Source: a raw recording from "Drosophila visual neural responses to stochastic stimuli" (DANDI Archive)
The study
The authors changed ion channel expression in single cell types of the fly motion-detection circuit, to ask how the timing of excitatory and inhibitory inputs bears on the speed tuning of motion detection. The direction-selective cells are T4 (light edges) and T5 (dark edges); the amacrine cell CT1 inhibits T4.

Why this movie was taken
It is one of many recordings of CT1 in control and manipulated flies, collected to measure visual responses, and was not chosen for what it shows. A living female Drosophila carries RNAi against the calcium channel cacophony in CT1. CT1 expresses GCaMP6f, which brightens as calcium rises. Two-photon imaging of the optic lobe (930 nm); one fluorescence panel. The exact region and scale are not recorded. Visual stimuli were used in the session, but what was shown during this clip is not stored. The clip is an excerpt (raw frames 725-1504 of 11577), with 4 raw frames averaged per movie frame, about 0.31 s apart, 0 to 59.69 s, assuming 13 Hz (a series header says 3 Hz). Averaging hides faster changes. The stored frames appear already motion-corrected, so black margins and jumps can occur; stripes or uniform flicker are probably stray stimulus light. Contrast is fixed within this movie only.

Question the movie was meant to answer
How does calcium in CT1 behave over time during visual stimulation when cacophony is targeted by RNAi?

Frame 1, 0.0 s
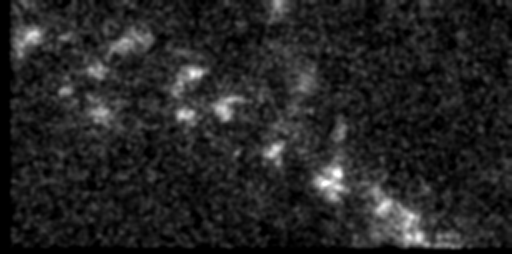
CT1 is a single giant amacrine cell per optic lobe that sends a terminal into nearly every column of medulla layer M10, where T4 dendrites lie, and of lobula layer Lo1, where T5 dendrites lie. In earlier work its terminals behaved as nearly isolated electrical compartments, so one neuron can act as many local units. In M10, columnar ON inputs such as Mi1 depolarize a terminal, calcium enters, and GABA release inhibits T4. How quickly that inhibition rises and decays should help set the speed T4 prefers. Cacophony, the fly's Cav2-type channel, normally carries much of the presynaptic calcium current, so the RNAi tests how far the terminal signal depends on it, although this clip cannot show how complete the knockdown is.

CT1 appears here as separate GCaMP6f-bright clusters strung along a sloping band, which fits a row of columnar terminals in one synaptic layer, probably M10 or Lo1. The terminals are unequally bright, and the strongest cluster resolves into several lobes, probably branches of one terminal or close neighbours. Some signal persists despite the RNAi, but one frame cannot separate calcium from differences in indicator amount or focus, nor tell rest from a visual response.

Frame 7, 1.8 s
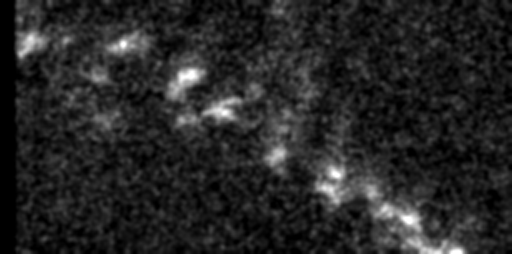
CT1's terminals brighten together along most of the band, a first candidate for a shared calcium rise. Signal sags until about 1.2 s. Then, within two successive averaged frames, terminals at the upper end, in the mid-band, in the large cluster and along the lower chain all gain, by about 40% on average. Input common to many columns, such as a wide-field stimulus, could drive separate terminals in step even though each is nearly isolated electrically. If so, calcium can still rise despite cacophony RNAi, through residual Cav2 or other routes such as different calcium channels or receptors.

The reading is not secure. The small terminal just below the branched mid-band one stays dim, and another just outside the band fades. The correction margin shifts at 1.5 to 1.8 s and one terminal changes from a compact to a branched outline, so brain movement may have brought different branches into focus. Nothing ties the rise to a stimulus, and a true response would need to recur while the tissue is still.

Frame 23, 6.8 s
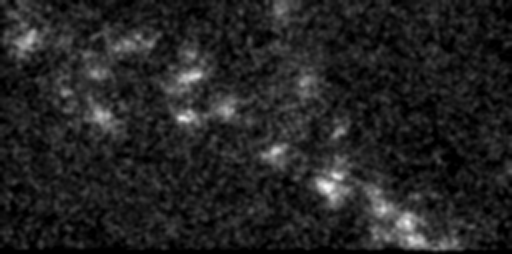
CT1's band swings up and down together here, though movement accompanies part of it. The rise begun by 1.8 s peaks near 2.5 s and is lost by 3.1 s. A second one, about 15% over the level just before it, lasts from 5.2 to 6.2 s and is clearest in the large cluster and lower chain. The small mid-band terminal and one away from the band are not dimmed by this second rise, unlike at 1.8 s, and the row largely keeps its outlines, so common input raising calcium fits it somewhat better than the first. It would imply calcium entry that survives the RNAi, but no stimulus time is known.

Depth still matters. When the upper of two adjacent mid-band terminals is branched and bright, as at 1.8 and 2.8 s, its small neighbour is weak; at 3.4 and 6.8 s the small one is compact and the upper one is dimmer. Calcium would normally change brightness rather than outline, so the plane probably passes through different branches.

By 6.8 s most of the band has faded, while the small terminal and the one away from the band hold up. The correction margin also shifts, so this fall cannot be credited to calcium clearance.

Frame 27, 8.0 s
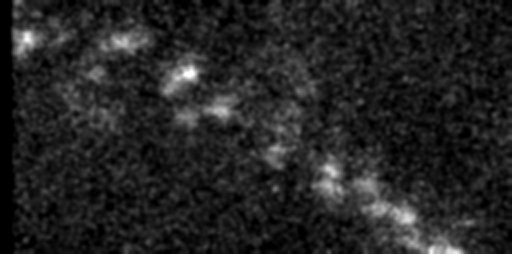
CT1's terminals change in opposite directions, and probably not from calcium alone. One terminal toward the upper end of the band brightens stepwise from 7.1 to 7.7 s, while the small mid-band one and another outside the main band fade over the same second. A stimulus crossing the columns could do this, since neighbouring CT1 terminals can respond independently, and about half a second is slow enough for GCaMP6f to follow.

The tissue is also drifting, however: the correction margin widens steadily from 7.4 s. The brightening terminal gains an elongated tail, and the large cluster lower in the band splits into two lobes as its lower one dims. Gradual changes of outline suit a slow tilt or shift in depth that brings some branches into focus and loses others. Unlike the swings earlier in the clip, this change is not shared along the band, so the interval adds no clear evidence for or against calcium entry surviving the RNAi.

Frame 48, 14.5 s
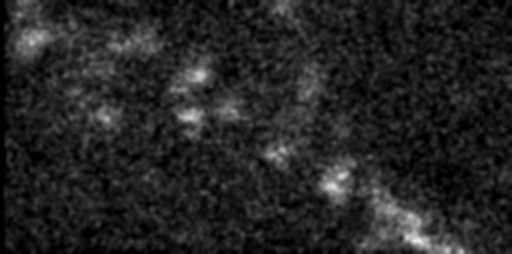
CT1 gives another candidate for a shared calcium rise, one of its brightest states so far. Between 8.0 and 9.2 s, terminals at the upper end, in the mid-band and along the lower chain all brighten, by about 30% on average, and the band stays near that level to 10.2 s. The surrounding tissue changes little, which argues against stray stimulus light. The small mid-band terminal brightens too, the off-band one stays faint throughout, and the row mostly keeps its outlines, so a simple return from another depth is not an easy explanation. A wide-field stimulus driving many columns could do this, and would imply calcium entry that survives the RNAi, through residual Cav2 or another route. However, the terminals also look crisper at 9.2 s as the correction margin narrows, so better focus could explain part of the rise.

Most terminals then fade unevenly over several seconds, which is less likely to be calcium clearance alone. By 14.5 s the elongated upper terminal has broken into a smaller spot and a faint remnant, while the small mid-band one and another off the band stand out, and faint processes appear above. This resembles the pattern at 6.8 s, so the tissue has probably drifted back towards that depth.

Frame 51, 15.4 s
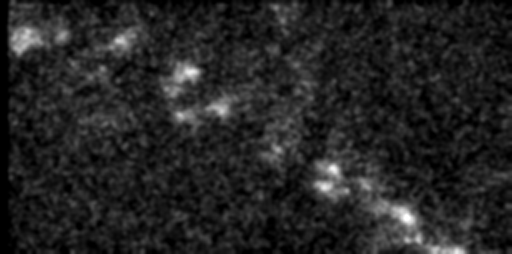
CT1's terminals again change in opposite directions, which fits the imaging plane moving through the arbor better than a shared calcium signal. The off-band terminal fades from 14.8 s and is nearly lost by 15.4 s. The small terminal beneath the branched mid-band one holds until 15.1 s, then dims, while its neighbour further down the band brightens from 14.8 s. Over the same second the elongated upper terminal becomes compact and better defined, and the large lower cluster separates into two distinct lobes as the correction margin widens.

This combination, with off-band and small terminals weakening while the large cluster splits, also appeared around 8.0 s, so the tissue probably moves between similar depths. The band is no brighter now than it was at 8.0 s, and well below its level at 9.2 s. Reaching this depth therefore does not by itself produce the bright state, which leaves the shared rise at 8.0 to 9.2 s a fair calcium candidate. Column-by-column input could still dim or brighten single terminals within half a second, but calcium alone would not readily reshape them, so this interval leaves the effect of cacophony RNAi unresolved.

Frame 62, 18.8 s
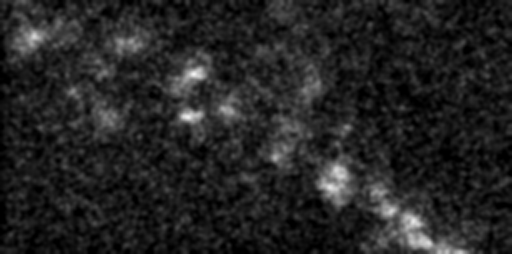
CT1's band brightens gradually, a slow candidate for a shared calcium rise, and then partly loses focus. From 15.4 s the upper end, the mid-band group and the large cluster build to a level about 30% higher, held from 17.5 to 18.5 s. The small mid-band terminal gains as well, and the outlines change little, so common input raising calcium through residual Cav2 or other routes is possible. The correction margin narrows steadily over the same stretch, however, so slow drift into better focus could account for some of the gain. The climb takes about two seconds, slower than GCaMP6f itself needs, and no stimulus time is known.

Between 18.5 and 18.8 s the upper-end terminals fade and blur, the small mid-band terminal becomes compact, the off-band one reappears, and the large cluster's lobes merge. Much of this resembles 6.8 and 14.5 s, and the correction margin nearly disappears with it. The tissue has probably moved back to that depth, so the fading is poor evidence of calcium clearance.

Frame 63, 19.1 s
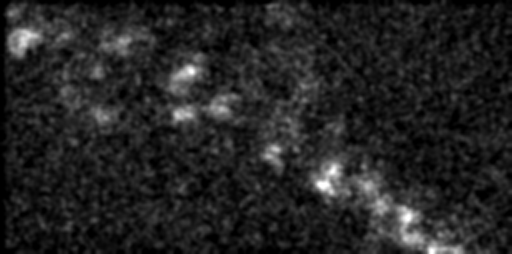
CT1 shows a mixed change within one averaged frame that again looks more like movement than a shared calcium signal. The end terminal at the top of the band, blurred at 18.8 s, becomes compact and bright. The large cluster separates into two sharper lobes, and one spot in the lower chain strengthens. Meanwhile the small mid-band terminal dims and broadens, and the chain's middle members gain little. The whole row also shifts slightly together as the correction margin returns.

GCaMP6f can rise within 0.3 s, so local calcium entry in a few columns remains possible, but calcium would not move the whole row. The quick recovery of the end terminal supports the view that its fading was loss of focus, not calcium clearance. The off-band terminal is weaker but still present, so the plane has probably shifted only partway towards the depth seen around 15.4 s. The effect of cacophony RNAi cannot be judged from this step.

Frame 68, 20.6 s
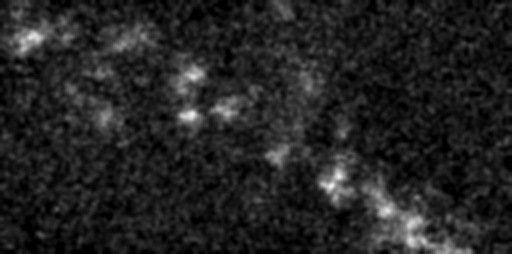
CT1 shows no shared calcium rise here. From 19.1 to 20.3 s the same terminals keep roughly the same signal, which again suits resting or tonic calcium. The large cluster's two lobes trade brightness, with the lower stronger at 19.1 s, the upper at 20.0 s and the two nearly equal at 20.3 s. Separate branches could take up calcium independently, but these swings last only a frame or two and are little larger than the noise, so they are not good evidence of local responses.

At 20.6 s the elongated upper terminal turns diffuse, the large cluster dims into several small spots, and the small mid-band terminal becomes bright and compact, while the off-band one is slightly stronger. This partly repeats the change at 18.8 s, and the correction margin shrinks again, so the tissue is probably moving back towards that depth. The dimming therefore says little about calcium clearance or the RNAi.

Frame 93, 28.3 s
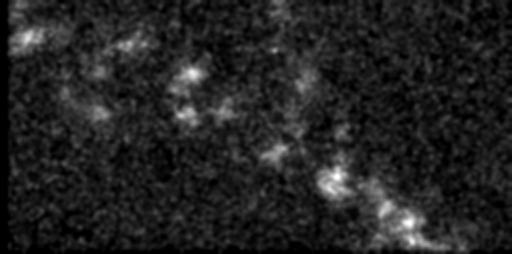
CT1 gives its clearest candidate so far for a shared calcium change. Nearly every terminal weakens from 20.6 s to a minimum at 22.8 s, the dimmest state yet. By 24.6 s the upper end, the mid-band group, the large cluster and the lower chain have all recovered, and the band's mean signal has nearly doubled in under two seconds, with little change in the surrounding tissue. In earlier depth shifts the small mid-band and off-band terminals stood out as the band dimmed; here they sink with it and rise again with it. The row largely keeps its outlines across the rise, so focus explains it less easily than the earlier ones. Common input to many columns, first relaxing and then returning, could do this by opening residual Cav2 or other calcium routes despite the RNAi. The terminals are also crisper at 24.6 s and the correction margin widens, so movement is not excluded, and no stimulus time is known.

Afterwards, the large cluster and chain stay fairly bright to 27 s and fade only modestly by 28.3 s, while mid-band terminals change unequally. The off-band terminal returns, so this later phase cannot give a reliable calcium decay time.

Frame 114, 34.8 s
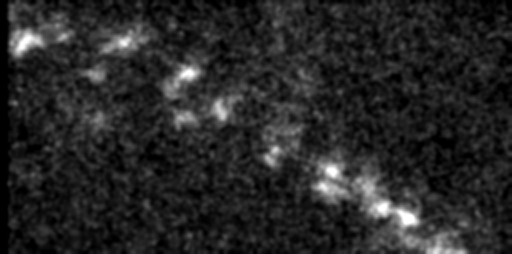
CT1's synaptic band brightens between 33.8 and 34.8 s, but the tissue probably returned to a different depth at the same time. For about five seconds before this, the upper-end and branched mid-band terminals stay weak, lowest around 29.5 and 32.6 s. The small mid-band terminal and the off-band signals persist, and the large cluster holds a rounded outline with shifting bright spots. Within that stretch the lower chain and large cluster dip between 32.0 and 32.6 s, the chain losing roughly a third of its signal, and the chain regains part of it by 33.8 s. Reduced input to the lower columns could do this, but no rise stands out, and the rest suits resting or tonic calcium seen from one depth.

By 34.8 s the upper end, branched mid-band terminal and lower chain are all much brighter. Common input driving calcium through residual Cav2 or other routes could do this. However, the off-band signals and the faint process above the band fade, the small mid-band terminal weakens, and the large cluster splits into two separated lobes. Calcium entry alone would not readily produce that combination. The rise to 24.6 s did not show this reversal, since small and off-band terminals recovered along with the band, so it remains the better calcium candidate.

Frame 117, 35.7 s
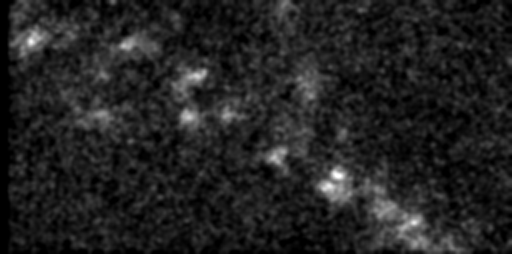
CT1's bright state lasts at least 0.6 s and then ends mostly within one averaged frame, probably because the tissue moves back in depth. From 34.8 to 35.4 s the upper-end terminals, branched mid-band terminal, large cluster and lower chain stay well above their earlier level, with only modest, uneven fading. By 35.7 s the upper end and chain are dimmer and more diffuse, and the terminal beside the small mid-band one loses the thin process it showed at 35.1 to 35.4 s.

GCaMP6f can fall this quickly, so calcium clearance after a shared input is possible. However, over the same step the small mid-band terminal becomes brighter and more compact, the lower off-band signal broadens, and the faint process above the band returns. The large cluster keeps two bright spots, now closer together. This reverses much of the change seen by 34.8 s, further weakening that rise as evidence for calcium entry surviving the RNAi.

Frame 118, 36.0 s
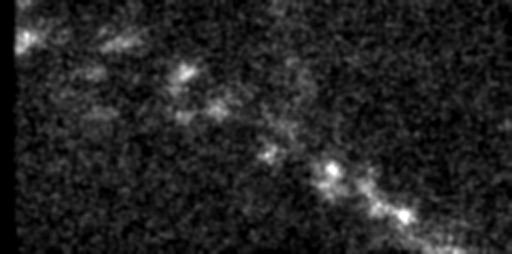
CT1's terminals change in opposite directions within one averaged frame, and the tissue has probably moved partway back towards the depth seen at 34.8 s. The lower chain sharpens from a diffuse patch into linked bright spots, and the upper lobe of the large cluster strengthens while its lower lobe dims and breaks up. The small mid-band terminal fades, its neighbour further down the band brightens slightly, and the elongated upper terminal becomes fainter and more drawn out. The lower off-band signal and the faint process above the band also weaken as the correction margin widens and the row shifts with it.

Local input to the lower columns could raise calcium this fast, and CT1's compartments would allow it, but calcium would not move the row or turn a blur into separate beads. Because the chain recovers within 0.3 s of its dimming, loss of focus now explains that dimming better than calcium clearance. This step gives no usable measure of calcium entry under the RNAi.

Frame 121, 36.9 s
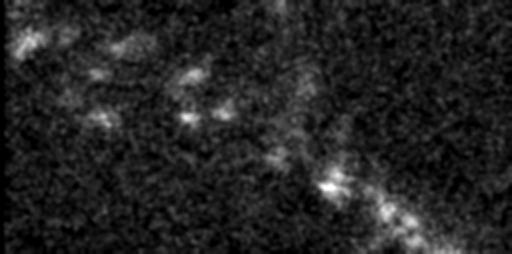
CT1's terminals change progressively over about 0.9 s, most likely because the tissue is drifting back towards the depth seen at 35.7 s, not because calcium rises across the band. In the large cluster, the lower lobe strengthens from 36.3 s while the upper one weakens, so they are nearly equal at 36.6 s and the lower one leads by 36.9 s. Meanwhile the lower off-band signal builds, the small mid-band terminal becomes brighter and more compact, and its neighbour further down the band turns faint and diffuse. The chain's brightest spot fades into several similar beads, and the correction margin narrows.

Independent calcium signals in the two lobes are possible, but the accompanying off-band gain and changes of outline favour depth. The lobes' trade at 19.1 to 20.3 s, which I treated as near noise, may therefore have been partly slow drift too. Nothing here measures calcium entry under the RNAi.

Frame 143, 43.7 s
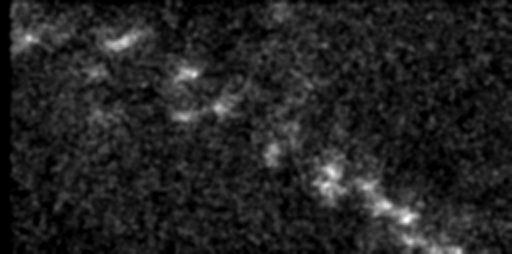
CT1 gives another good candidate for a shared calcium fall and recovery, smaller than the one from 20.6 to 24.6 s, and movement is again not excluded. By 38.2 s the lower chain and both lobes of the large cluster are brighter, but the off-band signal fades too, so a depth change could explain that rise. From 39.1 to 41.5 s the upper-end terminals, mid-band group, large cluster and chain all weaken, by about a third on average, and most recover by 42.5 to 42.8 s, though the end terminal only partly.

In earlier depth shifts the small mid-band terminal became bright and compact as the band dimmed; here it dims with the rest, and the off-band signal declines too. Common input relaxing and returning could lower and raise calcium this way, implying some entry despite the RNAi. However, the terminals also blur at 41.5 s, so a different depth or movement during averaging could spread their signal.

The recovery is brief: by 43.4 s the band has lost most of the gain within two averaged frames. By 43.7 s the end terminal has faded, its elongated neighbour has sharpened and the small mid-band terminal has stretched as the correction margin widens, so a shift in depth probably contributes to this second fall. No stimulus time is known, so neither fall can be assigned to stimulus offset.

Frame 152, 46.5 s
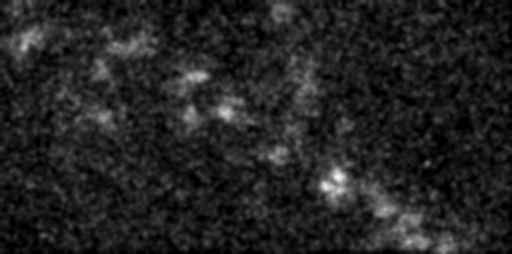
CT1 gives a candidate for a broad calcium rise, led by the large cluster, followed by a fade that looks more like movement. Between 44.0 and 45.2 s both lobes of the cluster, much of the lower chain, the end terminal and the small mid-band terminal brighten, by about 30% averaged along the band, while the elongated upper terminal briefly dips and ends no brighter. The arrangement stays roughly the same. Input shared by many but not all columns could do this, using calcium entry that survives the RNAi. However, the off-band signal gains too, and the cluster's lower lobe, small terminal and off-band signal have strengthened together in earlier depth shifts, so a small change in depth could also favour them.

By 46.5 s the chain and elongated upper terminal turn diffuse, the off-band signals and faint process above the band strengthen, and the correction margin at the band's upper end disappears. This suggests a return towards the depth seen at 18.8 s, but only partly: the small mid-band terminal is now dim and spread out, while its neighbour stays compact and bright. Depth therefore probably explains most of the fade, though independent calcium changes in that pair remain possible.

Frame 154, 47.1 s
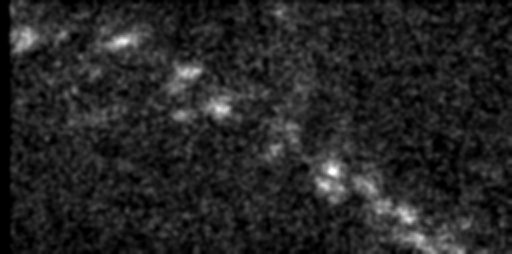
CT1's terminals regain definition over about 0.6 s, most likely because the tissue moves back from the depth reached at 46.5 s, with no clear shared calcium rise. The off-band signals and the faint process above the band weaken by 46.8 s, while the branched mid-band terminal brightens and shows its second branch. By 47.1 s the elongated upper terminal has condensed into a bright streak and the lower chain has resolved into separate beads. The row shifts together as the correction margin returns.

Input shared across columns could raise calcium this fast through residual Cav2 or other routes. However, the small mid-band terminal shrinks and dims, its neighbour further down the band stays about equally bright, and the large cluster mainly rearranges its lobes. The quick recovery of the chain and upper terminal supports the view that their fade by 46.5 s was loss of focus, not calcium clearance. The RNAi effect remains unresolved.

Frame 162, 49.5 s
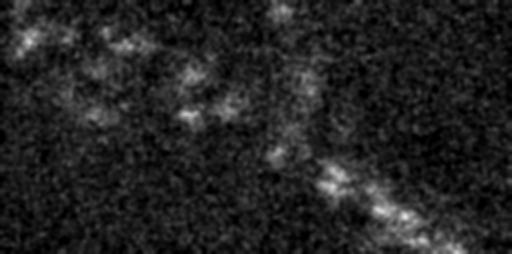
CT1's band brightens modestly and then dims within one averaged frame, the dimming probably because the tissue moves in depth again. From 47.1 to 48.0 s the average signal rises by about 20%, and it stays up until 48.9 s. The large cluster and the lower chain gain most, the end terminal and branched mid-band terminal less, while the off-band signal stays low and outlines change little. Input shared across columns could raise calcium this way through residual Cav2 or other routes, but the correction margin narrows as it happens, so improving focus could contribute. The small mid-band terminal strengthens slightly while its neighbour further down the band gains little, so the columns do not all follow one time course.

By 49.5 s the elongated upper terminal breaks into faint patches and the branched one turns diffuse, while the off-band signals and the faint process above the band strengthen. The small mid-band terminal stays bright and compact, and the correction margin has gone. This resembles 18.8 s more closely than 46.5 s did, so the abrupt dimming is poor evidence of calcium clearance and leaves the RNAi effect unresolved.

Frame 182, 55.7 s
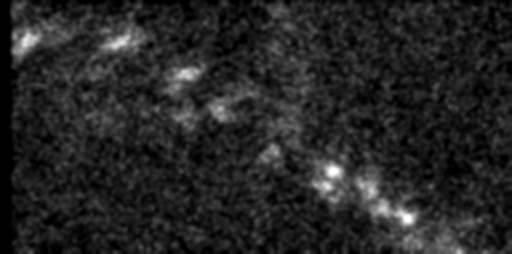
CT1 most likely passes through one more depth cycle here, with no convincing calcium rise shared along the band. By 51.7 s the elongated upper terminal and the branched mid-band one regain definition as the off-band signals fade. By 54.8 s both are dim and diffuse again, the lower chain blurs, and the lower off-band signal returns. At 55.7 s the upper terminals and chain sharpen once more while the off-band signals and the small mid-band terminal weaken and the correction margin reappears.

The large cluster largely follows this cycle: its upper lobe leads from 50.5 to 52.6 s, its lower lobe at 54.8 s, and its upper lobe again at 55.7 s. The same pairing with off-band signal occurred at 36.0 to 36.9 s, which supports depth over independent calcium signals. One exception is the upper lobe's brightening by 50.5 s, while the small mid-band terminal and off-band signals were still clear. Local calcium entry surviving the RNAi could explain that, but so could a slight tilt.

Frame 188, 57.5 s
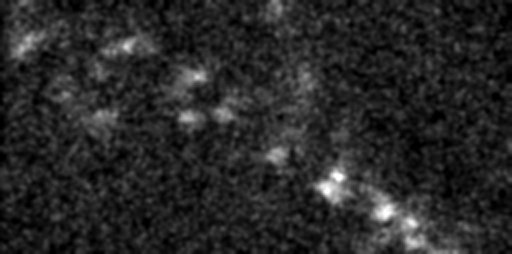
CT1 holds a mostly steady signal from 55.7 to 57.2 s, which suits resting or tonic calcium, and then the tissue probably starts another shift in depth. Through the steady stretch the upper-end terminals, branched mid-band terminal, large cluster and lower chain all persist. Individual chain beads and the cluster's lower lobe fluctuate from frame to frame, without a lasting or shared rise. From about 56.9 s the whole field, including tissue without terminals, becomes slightly brighter. That is probably background or stray stimulus light rather than calcium, and the band shows no shared rise beyond it.

By 57.5 s the upper terminals and branched one are dimmer and more diffuse, the small mid-band terminal is compact, and the off-band signals strengthen as the correction margin disappears. The cluster's lower lobe broadens and rivals the upper, the same pairing with off-band signal seen at 36.9 and 54.8 s, so loss of focus explains the upper fade better than calcium clearance.

The chain, however, keeps bright, distinct beads this time, unlike at 54.8 s. Local calcium entry surviving the RNAi could sustain it, but a tilt or incomplete shift would do the same.

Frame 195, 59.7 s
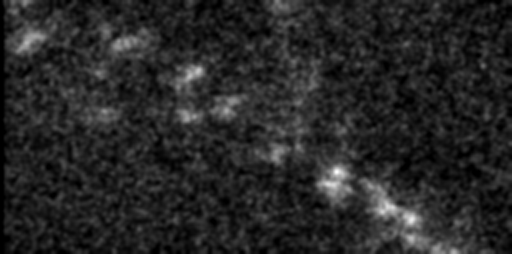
CT1 ends the clip without a convincing calcium response, its terminals fluctuating around what is probably resting or tonic calcium. The large cluster and lower chain lose definition together by 58.2 s and regain distinct bright spots by 59.1 s, while the upper terminals and branched mid-band one persist. The small mid-band terminal follows a similar course, diffuse around 58.2 to 58.5 s and compact again at 59.1 s, with the lower off-band signal partly returning. Input to the lower columns could relax and recover this fast, but the total signal along the band hardly changes as the beads blur and sharpen, so movement fits better. The chain's beads therefore offer little support for the sustained local calcium entry suggested at 57.5 s.

By 59.7 s the cluster and chain are dimmer and softer once more. Across the clip, CT1 keeps its GCaMP6f signal and the band repeatedly swings together, best from 22.8 to 24.6 s. These swings may be calcium that still enters despite the RNAi, but without stimulus times or a measure of depth, cacophony's contribution stays unresolved.

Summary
CT1 is one amacrine cell whose columnar terminals inhibit T4. Calcium entering each terminal should drive that inhibition, and in earlier work the terminals acted as independent units (PMC7069908). Here, GCaMP6f marks a persistent row of unequally bright terminals in one synaptic layer, probably M10 or Lo1. Two kinds of change are mixed. In the first, outlines change and off-band signals move opposite to the row: terminals blur near 18.8, 46.5 and 49.5 s as off-band signals return, and the bright state at 34.8 s reverses this. A brain moving through a few depths suits these best. In the second, most of the row brightens or dims together with its pattern largely kept. The best case is a fall to 22.8 s and a near doubling by 24.6 s, with small and off-band terminals following. Smaller ones include rises by 9.2, 17.5 and 48.0 s and a fall of about a third from 39.1 to 41.5 s that mostly recovers by 42.8 s. Shared calcium changes could explain these, although blur or drift accompanies most. Between them the signal holds roughly steady, as at 55.7 to 57.2 s, consistent with resting or tonic calcium.

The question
The movie answers it only in part. With cacophony targeted, CT1 keeps visible GCaMP6f signal from 0.0 to 59.7 s, and the row swings together repeatedly, mostly by 20 to 40%, without a clear regular period. The rise from 22.8 to 24.6 s is probably calcium, and would mean that some entry survives the RNAi; the one at 34.8 s cannot be read as calcium alone. Recordings from one control fly and one other RNAi fly each contain a rise of about 40% across the row within roughly half a second, sharper than the best rise here. Too few flies, with unknown stimuli, were compared to say that cacophony causes this difference. Stimulus times, more control flies, knockdown level and a depth reference would be needed.

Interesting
1. Nearly all terminals dip to 22.8 s and recover by 24.6 s, with a smaller dip and recovery at 39.1 to 42.8 s. Input shared across columns, or the fly's state, might set CT1's calcium level. The shared change is certain; calcium as its cause is moderately likely. Volumetric imaging with a calcium-insensitive red marker and stimulus timing would test this.

2. The large cluster and lower chain are often brighter than the small mid-band terminals (0.0, 34.8, 59.7 s). Columns might differ in tonic calcium, terminal size or indicator amount. The difference is fairly certain where depth is similar, but its cause is not. A ratio of GCaMP6f to a red marker, before and after blocking calcium entry, would separate these.

3. Off-band signals and the faint process above the row rise and fall together and opposite to the elongated upper terminal, without a clear regular period. The fly's own movements, such as muscle contractions, might displace the brain. Displacement is likely; its source is a guess. Filming the proboscis and legs while tracking depth, then immobilizing the muscles, would test this.

